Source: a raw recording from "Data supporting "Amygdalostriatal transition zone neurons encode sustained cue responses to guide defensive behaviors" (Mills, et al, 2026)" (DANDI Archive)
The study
The authors record from neurons of the amygdalostriatal transition zone (ASt), between the amygdala and the tail of the striatum, in freely moving mice during a Pavlovian task with a reward tone and a shock tone, and ask how these neurons represent threat and reward cues and how this relates to defensive behaviour.

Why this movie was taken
It is one of many single-trial recordings (imaged trial 10 of 30), not chosen for its content. The mouse (male Drd2-Cre, J670) is an unpaired control: tones do not predict reward or shock. This trial is the control counterpart of the shock tone. Drd2-expressing ASt neurons carry a calcium indicator (not named), brighter when a neuron is active, imaged with a one-photon head-mounted Miniscope. Left: fluorescence, mostly out-of-focus glow. Right: local change from each pixel's baseline (30th percentile of the clip), smoothed, diffuse background subtracted, on a narrow scale (-0.1 to +0.8 raw units); active cells would be bright spots, paired light and dark edges residual motion. Motion-corrected by the authors; 159 frames over 21.06 s (about 0.13 s each, 2 raw frames averaged). Tone starts at 8.7 s, nominally 10 s long; shock or reward deliveries are not logged. Reward-port visits: 0.0-0.9, 5.4-7.4, 13.1-13.8 and 19.5-21.1 s. Spatial scale not recorded.

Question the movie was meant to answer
Does the activity of Drd2 ASt neurons change around an unpaired tone or the mouse's movements, and if so where and when?

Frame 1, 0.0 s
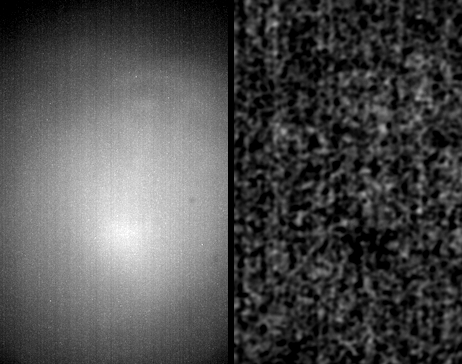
At most one Drd2-expressing neuron of the amygdalostriatal transition zone is weakly active at this moment, while the mouse is at the reward port and the tone is still 8.7 s away. In the baseline-subtracted view, a cell-sized patch on the left, above mid-height, stands out slightly from the fine mottling. A few other patches in the upper half barely exceed it, and a single frame cannot separate weak calcium signals from noise. The raw fluorescence is a broad glow from indicator in many cells and processes above and below focus, so its bright centre does not mark an active group.

In striatum generally, most Drd2 cells are GABAergic spiny projection neurons. They rest at hyperpolarised potentials and fire sparsely until converging excitatory input, here probably from cortex, thalamus and amygdala, depolarises them together. Spiking then opens voltage-gated calcium channels, and the indicator brightens quickly and fades over roughly a second, so low fluorescence change is the expected resting state.

Because this mouse's tones predict neither shock nor reward, the trial tests what these neurons do with sound or movement alone. A response locked to the tone would suggest sensory or novelty drive, whereas one locked to port visits would suggest an action-related signal.

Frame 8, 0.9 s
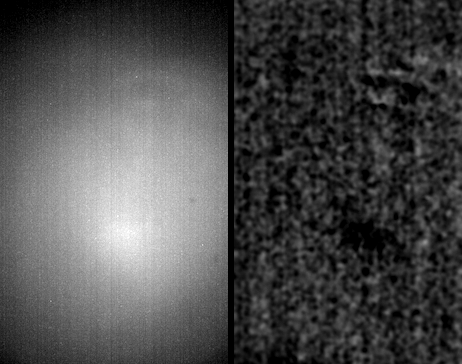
One Drd2 neuron was probably briefly active while the mouse sat almost still at the port. A compact, cell-sized spot on the left of the field, above mid-height, peaked at about 0.1 s, lost half its brightness over roughly 0.4 s and sank into the mottling by about 0.8 s. One of the faint patches at 0.0 s lies at the same place, so that patch was part of this signal rather than noise.

A short burst of spikes at or just before the start of the clip, with calcium then cleared from the soma, would fit this smooth fade. A slight focus shift is the main alternative, since the fade is quick for many calcium indicators. The weaker patches to its right at 0.3 s are less certain.

By 0.9 s, as the port visit ends, the paired light and dark edges at upper right are more likely tissue motion than firing. The persistent dark patch over the brightest glow is not evidence of inhibition. The population remains largely quiet, and one event cannot establish port-related coding.

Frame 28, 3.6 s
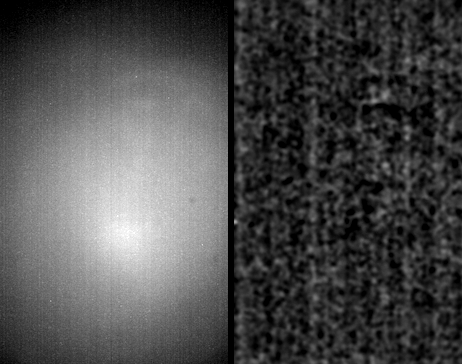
The Drd2 neurons stay largely quiet after the mouse leaves the port, with at most one or two cells weakly active. The left-hand spot from the port visit does not return. The best new candidate is a compact, cell-sized spot in the upper right, just below the shifting edges, with a fainter, broader patch beside it. It is only a trace at 2.4-2.5 s, clear from 2.9 to 3.3 s and hardly distinguishable by 3.6 s. A rise and fall within about half a second could be a brief burst of spikes. However, the mouse is running and the dark arc beside the spot is strong at the same moments, so a displaced cell or border structure is at least as likely.

The paired edges strengthen at 1.3 s, almost vanish at 1.9 s, return by 2.7 s and have shifted by 3.6 s. Such reversals fit brain movement, perhaps at a vessel border, rather than calcium kinetics. The dark patch I called persistent also fades and returns, further evidence against inhibition. Nothing here is tied to a cue: the tone is about 5 s away.

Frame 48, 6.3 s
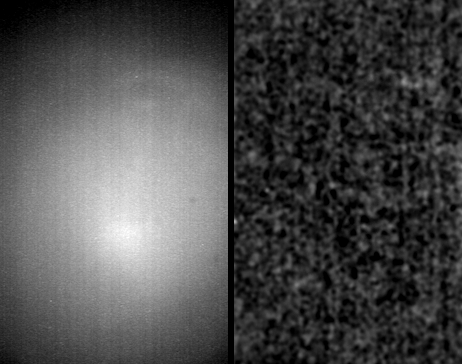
The Drd2 neurons show no convincing activity as the mouse goes from being away from the port to entering it at 5.4 s. No cell-sized spot holds its place across these frames, and neither of the earlier candidates clearly reappears, so port entry does not visibly recruit the cell seen in the first visit. That weakens a consistent port signal, although sparse or weak firing could be hidden in the noise.

The largest change is probably mechanical. The paired edges at upper right peak at 4.0 s, mostly collapse by 4.5 s, are gone at 4.9 s and faintly return at 5.3 s. They vanish while the mouse is running fast toward the port and stay weak once it is still there, so the brain's position does not simply follow running speed; head posture may matter more. A faint, broad brightening at 5.9-6.3 s lies about where the dark band was, so tissue displacement explains it better than neurons firing at the port. The 3.2 s spot, close to these edges, now looks less secure as a neuron. With the tone still 2.4 s away, this is the quiet pre-tone state.

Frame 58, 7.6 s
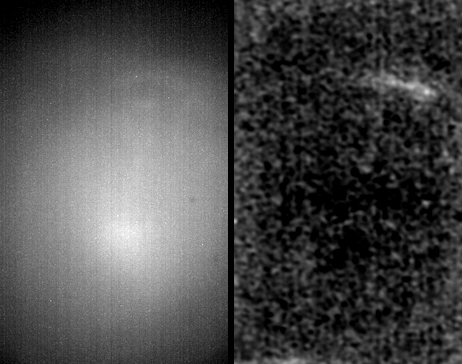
The Drd2 neurons still show no convincing activity through the rest of the port visit, and the sharp change just after the mouse leaves at 7.4 s is probably the brain moving. A faint patch at upper right lingers from 6.3 to 7.3 s, then gives way by 7.6 s to a bright, slanting streak several times longer than the earlier cell-sized spots. A calcium rise could be this fast, but the streak lies along the border where the paired edges shifted before, and the middle of the field darkens at the same time. A tilt or focus shift as the mouse withdraws would explain both, so the darkening is not good evidence that neurons were inhibited. Active processes along that border cannot be fully excluded.

A small spot left of the streak at 7.2 s is absent in the neighbouring frames, so it is probably noise. Leaving the port therefore disturbs the tissue without visibly recruiting cells, about 1 s before the tone.

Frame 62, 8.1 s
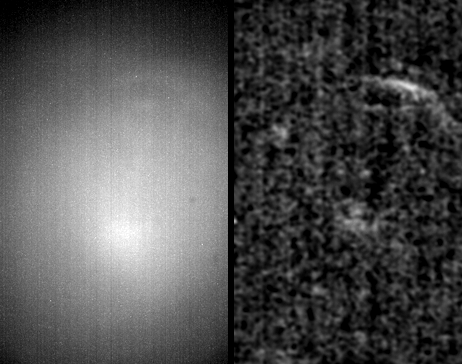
The left-hand Drd2 neuron brightens a second time, about 0.6 s after the mouse leaves the port. A compact, cell-sized spot stands out at 8.0-8.1 s in the same place as the candidate from the first port visit, which makes a real neuron there more likely. A brief burst raising somatic calcium would fit. However, the whole raw field dims by about 2% around 7.6-7.9 s and rebounds by about 5% by 8.1 s, just as the spot appears, so tissue moving back into focus could also have revealed it. With the tone still 0.6 s away, sound cannot be the cause.

That rebound is too fast for blood-volume change and involves the whole field, so it points to a mechanical or optical shift. The central darkening deepens at 7.7 s and largely lifts by 8.1 s, while the upper-right streak sharpens into an arc with a dark band beneath, again supporting displacement over inhibition. The broad patch growing just above the brightest glow is probably also displacement, though out-of-focus activity is possible. A small spot at right lies at a dark speck in the raw view, so it is unlikely to be a neuron.

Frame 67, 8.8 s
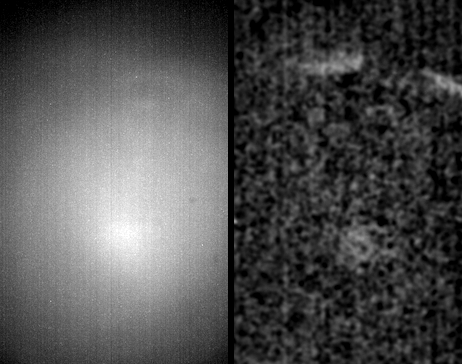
The Drd2 neurons show no clear response in the first 0.1 s of the tone, although that is very early for a calcium signal to build up in the soma. What changes at 8.8 s is probably tissue position. The upper-right arc and its dark band fade gradually from 8.3 to 8.7 s, as if the brain were settling, then within one frame two elongated bands appear on either side of where the arc was. They are much longer than the cell-sized spots and lie along the same border. The mouse's average speed rises from slow movement over the preceding second to running in the second that spans tone onset. It may have started to move in response to the sound, but one coincidence cannot separate that from spontaneous movement.

The left-hand neuron's second signal is already fading at 8.3 s and lost by 8.4 s, before the tone. The raw field stays bright throughout, so the loss is not simply a return of the earlier dimming: a tiny calcium transient or a focus shift remains possible. The broad patch drifts from just above the brightest glow to just below it, which fits shifting out-of-focus fluorescence better than a fixed group of firing cells.

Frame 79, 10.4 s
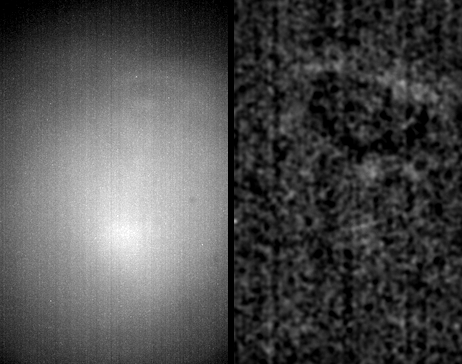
The Drd2 neurons show no clear population response in the first 1.7 s of the tone, long enough for a strong calcium rise to have appeared. No compact spot holds its place, and the left candidate does not return, though weak or sparse firing could be missed.

The one signal with a calcium-like time course is the left-hand band at the upper border: it peaks near 9.1 s, stays in place and fades unevenly until barely visible at 10.4 s. Tone-driven activity in processes there is possible. However, it is much longer than the cell-sized candidates, and the bands to its right rearrange with dark partners at 9.3-9.6 s and collapse by 9.9 s, so movement is more likely, perhaps the mouse reacting to the sound.

The broad patch just below the brightest glow persists to 10.1 s. At 10.4 s it is mostly lost, while a soft patch lies above the glow and tissue below the border darkens. This fits another shift better than inhibition.

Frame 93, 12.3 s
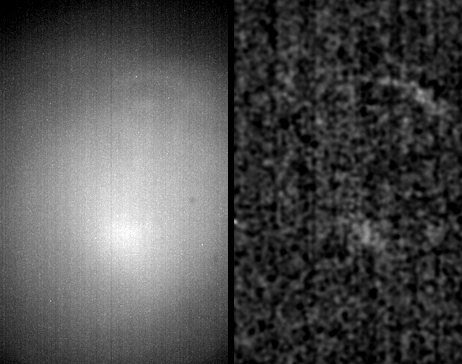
The Drd2 neurons still show no convincing tone response by 3.6 s into the sound, but the upper-right border gives the most calcium-like signal so far. A streak there brightens sharply between 10.4 and 10.7 s, stays strong at 11.1 s, then fades to a thin arc by 12.3 s. Firing in dendrites or axons could produce this fast rise and slow decay. However, the streak is far longer than a cell body, has a dark partner beneath it at 11.1-11.3 s, and resembles the one at 7.6 s, before any sound. A tissue shift followed by slow settling is therefore more likely.

The soft patch above the glow becomes a compact spot at 11.1 s and is gone by 11.3 s, so it is a weak neuron candidate at best. A second patch lies over the brightest glow itself from about 10.8 s and is broader from 11.3 s; small movement or focus changes alter fluorescence most there, and out-of-focus activity cannot be excluded. The darkening at 10.4 s largely lifts by 10.7 s, again arguing against sustained inhibition.

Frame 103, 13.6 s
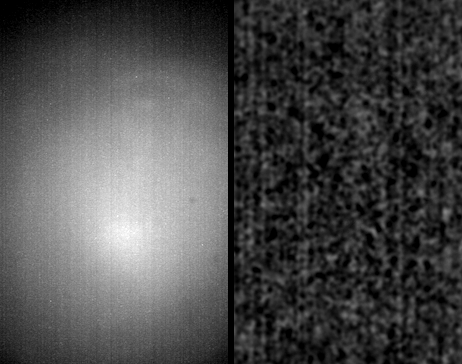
The Drd2 neurons return to their quietest state of the tone so far, and the mouse's port entry at 13.1 s recruits no visible cell. At 13.2-13.6 s no compact spot holds its place, so a second port entry passes without a response, as at 5.4 s. Only 0.5 s has elapsed, though, so a slow or weak calcium rise could still be missed.

Before that, the broad patch over the brightest glow strengthens at 12.5-12.7 s, drops sharply by 12.9 s and leaves only a trace until 13.3 s. Out-of-focus neurons firing together could produce this, but the patch has no cell-sized core, and the drop comes as the mouse is probably moving toward the port. A small focus or position change is therefore more likely. The upper-right arc is nearly lost by 12.5 s, before the patch drops, so the two need not share one cause. Neither signal lasts as a sustained tone response: by 13.6 s, 4.9 s into the sound, only mottling remains.

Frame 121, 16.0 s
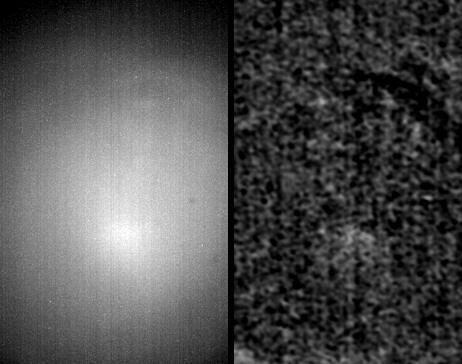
The left-hand Drd2 neuron probably brightens weakly again, while the rest of the visible population stays quiet. At 14.0-14.4 s only mottling is visible, which extends the wait after the 13.1 s entry to 1.3 s, so a strong but delayed port response is now unlikely. Then, at 15.2-15.5 s, a soft patch appears on the left and is lost by about 15.6 s. It lies within a fraction of a cell width of the spots seen at 0.1 and 8.1 s, and three returns to one place are hard to get from noise. It is dimmer and more diffuse than those, with faint signal below it, so a slightly defocused soma is as likely as a small burst. The upper-right edges are nearly quiet at the time, and the mouse is away from the port, 6.6 s into the tone.

From 14.8 s, about 1 s after the mouse leaves, a broad patch also returns near the brightest glow, strengthening by 15.6 s and persisting at 16.0 s. Out-of-focus neurons or neuropil could cause this gradual rise, but the patch lacks a cell-sized core and lies where focus changes matter most. The upper-right border shows a bright streak at 14.8 s, little at 15.2-15.6 s and a dark arc at 16.0 s. This reversal fits brain movement, not inhibition, although movement need not explain all of the patch. No sustained cellular response to the tone is evident.

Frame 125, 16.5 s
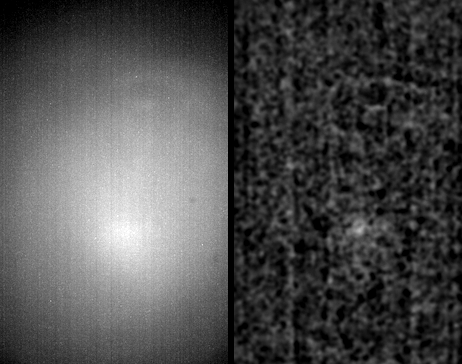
One Drd2 neuron, or a small out-of-focus group, may be becoming active near the brightest glow, and this is now harder to blame on sideways brain movement alone. The broad patch present since 14.8 s outlasts the movement and gains a roughly cell-sized brighter core, faint at 16.4 s and clearer at 16.5 s in nearly the same place. Meanwhile, the dark arc at upper right is strongest at 16.1 s, fades by 16.4 s and is gone at 16.5 s. The light and dark pair at the speck on the right disappears with it, so the tissue is probably returning close to its usual position.

A soma accumulating calcium amid glowing neuropil would fit, but the core is weak and has lasted only about two frames, where focus changes and noise are largest. If real, it comes 7.8 s into the tone and away from the port, too late for a simple onset response. Elsewhere the neurons stay quiet.

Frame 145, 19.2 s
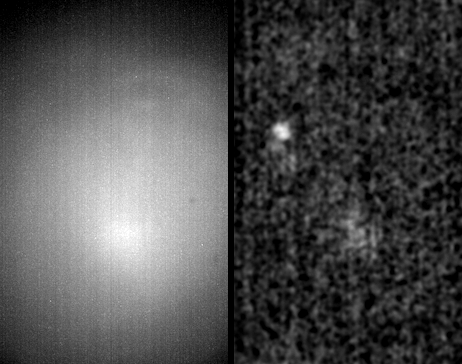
The left-hand Drd2 neuron is now probably active, giving the clearest cell-like signal of the movie. Its compact, cell-sized spot is faint at 18.8 s, clear by 18.9 s and bright at 19.1-19.2 s in the same place, while the upper-right edges, strongest at 18.3 s, have vanished. The cell therefore brightens as the visible image motion subsides, although the mouse is still running, which fits a burst of spikes loading the soma with calcium better than displacement. It lies where the weaker spots appeared at 0.1, 8.1 and 15.3 s, which supports a real neuron there. The fainter glow beneath it could be a dendrite or a second, out-of-focus cell.

The rise begins around the nominal tone end (18.7 s) and precedes the 19.5 s port entry, so tone offset, approach to the port or spontaneous firing could each explain it; one event cannot decide.

The broad patch near the brightest glow persists, but its core is inconsistent and diffuse again by 19.2 s, so my suggestion of a neuron there at 16.5 s looks weaker. No population-wide response accompanies either signal.

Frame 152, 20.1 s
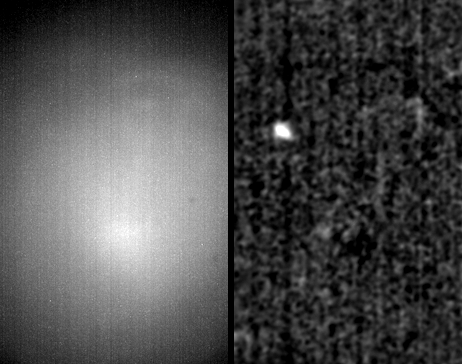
The left-hand Drd2 neuron is now strongly active, probably because a second burst of spikes has added calcium before the first load was cleared. Its cell-sized spot holds roughly steady from 19.2 to 19.5 s, then jumps by 19.7 s to the top of the display range. In the raw fluorescence it peaks at 19.7-19.9 s and is already falling by 20.1 s, although the change view still looks saturated. The spot keeps its place with no dark partner, and the jump comes before the upper-right arc faintly reappears at 20.0-20.1 s, so sideways displacement is an unlikely cause.

The raw field and the broad central patch both dim from about 19.5 s, as they did around the 13.1 s port entry, so a focus or posture change accompanies arrival. The same change at 13 s did not brighten this cell, which favours real firing now.

This second rise follows the 19.5 s port entry within about 0.2 s, but the cell was already active beforehand and entries at 5.4 and 13.1 s did not visibly recruit it. Arrival may have boosted ongoing firing, or the timing may be chance. The glow beneath also brightens at 19.7 s but is lost by 20.1 s. A thin dendrite clearing calcium faster than the soma could do this, as could a second cell or a focus change.

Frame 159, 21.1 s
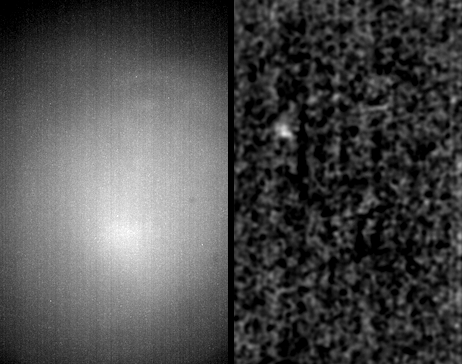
The left-hand Drd2 neuron dims sharply and then partly brightens again, probably because strong firing stopped and a few further spikes followed. Its soma leaves display saturation around 20.3 s and reaches a low at 20.5-20.7 s, still above its resting level, then recovers part of its brightness by 20.9-21.1 s in the same place. Pumps and exchangers removing calcium, followed by indicator unbinding, would produce the fall.

However, the raw signal halves in only about 0.4 s, whereas cells in a shock-trained mouse of this study took roughly 0.8 s or longer. The mouse has just come to rest, the raw field is dimming and the upper-right border changes from a streak to a diffuse patch to a thin line. A focus or position shift may therefore have steepened the fall, and could also contribute to the recovery.

The fall happens while the mouse is still at the port, so the cell does not simply report being there. Overall, this trial shows one convincing active neuron, strongly bright from near the nominal tone end, peaking after port entry and still active at the end, and no visible population response to the tone. One event cannot establish its cause.

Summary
Drd2 neurons of the striatum are mostly GABAergic projection cells that fire sparsely. They need converging excitation to spike; calcium then enters the soma, brightening the indicator until pumps and exchangers clear it. In this trial the visible population stayed almost silent apart from one neuron on the left, above mid-height. Its site brightened weakly three times, at 0-0.5 s during the first port visit, at 8.0-8.3 s and, most doubtfully, at 15.2-15.5 s. It then rose strongly from 18.8 s, jumped to a peak at 19.7-19.9 s, fell to a low at 20.5-20.7 s and partly recovered by 21.1 s, probably reflecting successive bursts and clearance. No convincing cellular response followed port entry at 5.4 or 13.1 s, or tone onset at 8.7 s. Streaks and paired edges at the upper-right border (for example 7.6 and 10.7-11.1 s), and darkening elsewhere, are better explained by brain movement than by firing or inhibition. A diffuse central patch, present for most of 8.0-12.8 s and again from 14.8 to 19.5 s, collapsed around both later port arrivals as the whole field dimmed, so posture or focus is its likeliest cause.

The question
The movie answers this partly. The unpaired tone evoked no visible population response or convincing single-cell onset response: the frames from 8.8 to 13.6 s show only mottling, movement-related bands and diffuse patches. This agrees with other work on the tail of the striatum, where neutral tones gave no detectable population signal [PMC12139847] and only about 8% of indirect-pathway neurons responded to tones [PMC9897731]. Weak, sparse or out-of-focus activity could be missed. Activity did change in one left-hand neuron, clearly at 18.8-21.1 s. Its rise began near the nominal tone end (18.7 s), before port entry at 19.5 s, and strengthened soon after entry. Entries at 5.4 and 13.1 s did not visibly recruit it, and two of its weaker signals came away from the port, so neither port entry nor presence explains its firing. It did not simply follow running speed either: it was dark through most of the running from 8.8 to 14 s. Tone offset, approach and spontaneous activity cannot be separated in one trial.

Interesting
1. The left neuron's site lit up four times, twice around port visits (0.1 and 18.8-21.1 s) and twice after leaving the port (8.1 and 15.3 s). It could encode some feature of approach, departure or motivational state, or fire by chance. I am confident that a real cell sits there, but not that each weak brightening was firing, because 8.1 s coincided with a field-wide shift and 15.3 s was diffuse. Align its trace to entries, exits and video-tracked movement across all 30 trials.

2. This neuron's calcium rose in two steps (18.8-19.2 and 19.7 s), then halved in about 0.4 s, faster than the cells of a shock-trained mouse in this study, before partly recovering. Successive bursts could explain the steps, but a focus change as the mouse stopped may have steepened the fall. I am fairly confident of the steps but not of their cause; analyse unclipped traces with focus-corrected imaging, ideally with simultaneous electrophysiology in comparable cells.

3. The whole field dimmed around the 5.4, 13.1 and 19.5 s port arrivals, and around entries in another unpaired control mouse. Head posture, haemodynamics or neuropil activity could each do this, and any of them could masquerade as a port-locked signal. Confidence in a neural origin is low; test with a calcium-insensitive reference fluorophore and two-photon imaging.

